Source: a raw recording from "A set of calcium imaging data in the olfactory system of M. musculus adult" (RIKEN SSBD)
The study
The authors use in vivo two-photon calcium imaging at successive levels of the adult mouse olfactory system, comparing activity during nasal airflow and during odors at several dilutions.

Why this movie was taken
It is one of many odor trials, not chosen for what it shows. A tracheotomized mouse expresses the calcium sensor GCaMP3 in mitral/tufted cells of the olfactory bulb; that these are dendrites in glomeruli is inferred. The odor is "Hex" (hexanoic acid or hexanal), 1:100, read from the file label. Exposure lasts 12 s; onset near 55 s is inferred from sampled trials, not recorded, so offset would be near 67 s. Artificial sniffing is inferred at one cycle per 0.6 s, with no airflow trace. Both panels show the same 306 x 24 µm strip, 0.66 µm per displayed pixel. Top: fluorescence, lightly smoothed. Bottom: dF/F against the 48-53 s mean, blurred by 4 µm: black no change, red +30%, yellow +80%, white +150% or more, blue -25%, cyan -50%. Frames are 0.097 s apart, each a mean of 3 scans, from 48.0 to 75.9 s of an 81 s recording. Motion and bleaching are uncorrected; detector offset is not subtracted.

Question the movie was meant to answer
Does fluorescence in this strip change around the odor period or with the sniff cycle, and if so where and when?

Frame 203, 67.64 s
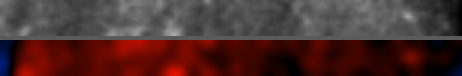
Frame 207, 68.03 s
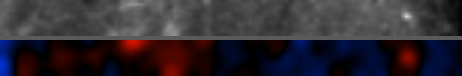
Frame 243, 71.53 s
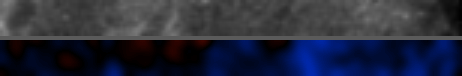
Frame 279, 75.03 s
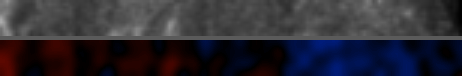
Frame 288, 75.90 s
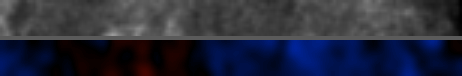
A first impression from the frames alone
Lasting post-odor depression does not follow response size: the stronger-plateau territory escapes it. Seen: the second territory reaches an equal or larger odor response (crests about 90%, late average 31-33%) yet returns to its pre-odor mean with its airflow rhythm mostly intact. The first domain (crests about 85%, late average about 25%) drops 6-10% below baseline, and its rhythm falls from 2.5-3% to about 0.6-1% for at least 8 s. The weakly responding mid-strip zone also sinks by about 5%. The border between the first domain and the mid-strip zone, sharp in raw fluorescence before odor, is faint afterward. Calcium load in the dendrites therefore does not predict the after-effect. Inference: the first domain may receive more sensitive receptors that start earlier, adapt further and recover slowly; that would join its early onset, faster decline and after-effect into one account. Glomerulus-specific presynaptic inhibition is an alternative.

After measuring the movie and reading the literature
After-odor dip spares the more strongly responding territory
After 12 seconds of odor, one patch of a mouse's olfactory bulb loses more than half of its sniff rhythm and dims below its starting level, while a neighboring patch that responded at least as strongly loses less; the order was the same in four of four trials from one field, although one trial's dimming is confounded by drift.

The tests that would settle the cause (blank trials, another field or animal, sensory-axon imaging, inhibition block) could not be run. What follows is four trials from one field.

In clean air, dendrites in this strip brighten and dim faintly with each artificial sniff. A 12 s odor drives two neighboring territories strongly. In movie 19 the right-hand territory, which starts first, then settles 8.2% below its pre-odor mean and its sniff rhythm falls from 2.6% to 0.7%. The left-hand one responded at least as much (crest 93% vs 83%, late mean 33% vs 24%), yet returns to baseline and keeps 83% of its rhythm. A weakly responding zone between them sinks 5%. The order repeats in 4 of 4 trials (right minus left -6.4 to -8.6 points) and in both display panels.

Some results limit this. The mean dip is clear of drift in 3 of 4 trials; trial 16 is not. Left's rhythm also falls, by 17-42%, in 3 of 4. Right's rhythm at least doubles again in 3 of 4 trials, and rises 1.8-fold in the other, before the movie ends, so the loss is deepest for a few seconds.

I think this is calcium, not optics. Dimming by blood or bleaching would shrink rhythm and mean alike; right loses 57-73% of its rhythm but 8-10% of its mean. Lateral shift after odor is at most 0.2 px, and the left-edge rhythm, probably motion, barely changes. Simulated lateral blur mimics right's texture loss but not its lower mean. Even so, a blur predictor beats the odor map in trial 17 and nearly equals it in trial 18, so a small z-shift or tilt remains possible.

'Does not follow response size' holds between these two territories but not within one: inside right, pixels with the larger odor change dip further (r -0.45 to -0.84, 4 of 4).

The proposed cause, an early, sensitive input that adapts more deeply, fits right against left: right leads by 0.07-0.09 s and declines more. It is one pair of territories, and the middle zone, latest of all, also sinks. Inhibition may add to it. The mechanism is untested.

The nearest paper opened, PMC4585128, shows that prolonged odor depresses later glomerular odor responses through sensory adaptation, uniformly across response sizes. In PMC8059884 adaptation differs between glomeruli and suppressed output goes with reduced glutamate. What is left as new is a seconds-long loss of plain-airflow rhythm that differs between two similarly responding territories. The likely source paper and the 'odor afterimage' paper were not accessible.

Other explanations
1. Glomerulus-specific inhibition, presynaptic (GABA-B) or lateral, about 28%. For: mid sinks after a weak, late response. Against: within R the dip is shallower where the odor response is weaker (4 of 4), which intraglomerular inhibition could also give. Not excluded; no pharmacology.

2. Focus or motion change, about 7%. Post-odor lateral shift is at most 0.2 px; the left-edge rhythm, probably motion, is nearly unchanged (12.1-12.5% before, 11.1-12.2% after). Simulated lateral blur reproduces R's texture loss but changes its mean by at most 0.15%. Against me: blur beats the odor map in trial 17 (beta 0.47 vs 0.23) and is close in trial 18 (0.42 vs 0.48). Real z-movement was not simulated, so a small z-shift or tilt is not excluded.

3. Blood-flow or pH dimming, under 5% as main cause. It would scale signal and rhythm together; the rhythm falls far more. It could add to the mean dip.

4. Bleaching, under 2%. R's rhythm recovers within the trial in 4 of 4 and its mean partly does.

5. Weaker airflow after odor, under 5%. L keeps 58-104% of its rhythm in the same frames; it may contribute in trial 16, where L falls most.

6. Slow excitatory tail in L hiding an equal dip, about 10% as a contributor. L is +0.7 to +1.9% at 68.4-69.6 s in trials 17-19, then near or slightly below zero.

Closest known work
Nearest opened: PMC4585128. Same: after prolonged odor (30 s), glomerular odor responses stay reduced (70% at 1 min, recovered by 6 min), attributed to sensory neuron adaptation, with habituation uniform whatever the initial response size. Differs: it tests later odor pulses, not clean-air baseline or sniff rhythm. Left as new: in one field, a below-baseline dip with loss of the plain-airflow rhythm that differs between two similarly responding territories.

PMC8059884 (opened by passages). Same: adaptation of glomerular glutamate depends on glomerulus and concentration, and mitral/tufted calcium suppression nearly always accompanies reduced glutamate, which favors reduced drive. Differs: the passages read concern 2-4 s odors, not a seconds-long dip after odor.

PMC8474650 (opened by passages). Same: output glomeruli differ in adaptation. Differs: argues for a bulb contribution and glomerulus-specific inhibition (supports rival 1); repeated odor pulses.

PMC13116878 (opened). Same: basal glomerular activity is partly airflow-driven and glomerulus-specific. Differs: no significant change with long odor, on a minutes scale.

PMC7378796 and PMC3610170 (opened by passages): baseline sniff-locking and within-odor habituation; the passages read show no lasting after-effect on airflow rhythm.

PMC4672005 (opened by passages): adaptation of mitral/tufted responses resembles a lower concentration; no clean-air after-effect in the passages read.

PMC11908152 (opened): no match for the post-odor terms searched.

Not openable: Lecoq 2009 (PMC6666444) and Patterson 2013 odor afterimage (PMC3761593), the likeliest place for a prior report.

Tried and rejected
- A check failed (function argument); rerun as a check.
- Response size as predictor across 13 segments: crest rho 0.05; mean response rho 0.48 in the opposite direction (bigger response, shallower dip). But within R the dip does follow the odor change in 4 of 4 trials, so the title holds only between territories.
- Onset latency as sole predictor: fails for the mid zone.
- Rhythm as pure motion: rejected. Zones keep different pre-odor phases in the same order (R, then L by about 12-26 degrees, then mid by about 51-59 degrees), and R's amplitude falls while the edge rhythm does not.
- Trial 16 as clean evidence for the mean dip: rejected because of its sham drift.
- Raw-data handling: averaging 3 scans (0.097 s, about 6 frames per sniff) acts alike on all zones before and after odor, so it cannot create the contrast. The gray panel's offset inflates percentages but not ratios, and the color panel agrees. No repeated frames; saturation under 0.1% of gray pixels. The excerpt ends at 75.9 s, so full recovery is unseen, and its 48-53 s baseline is what makes trial 16 ambiguous. The 24 um strip may cut each territory, so 'response size' is that of the visible part. No motion correction.

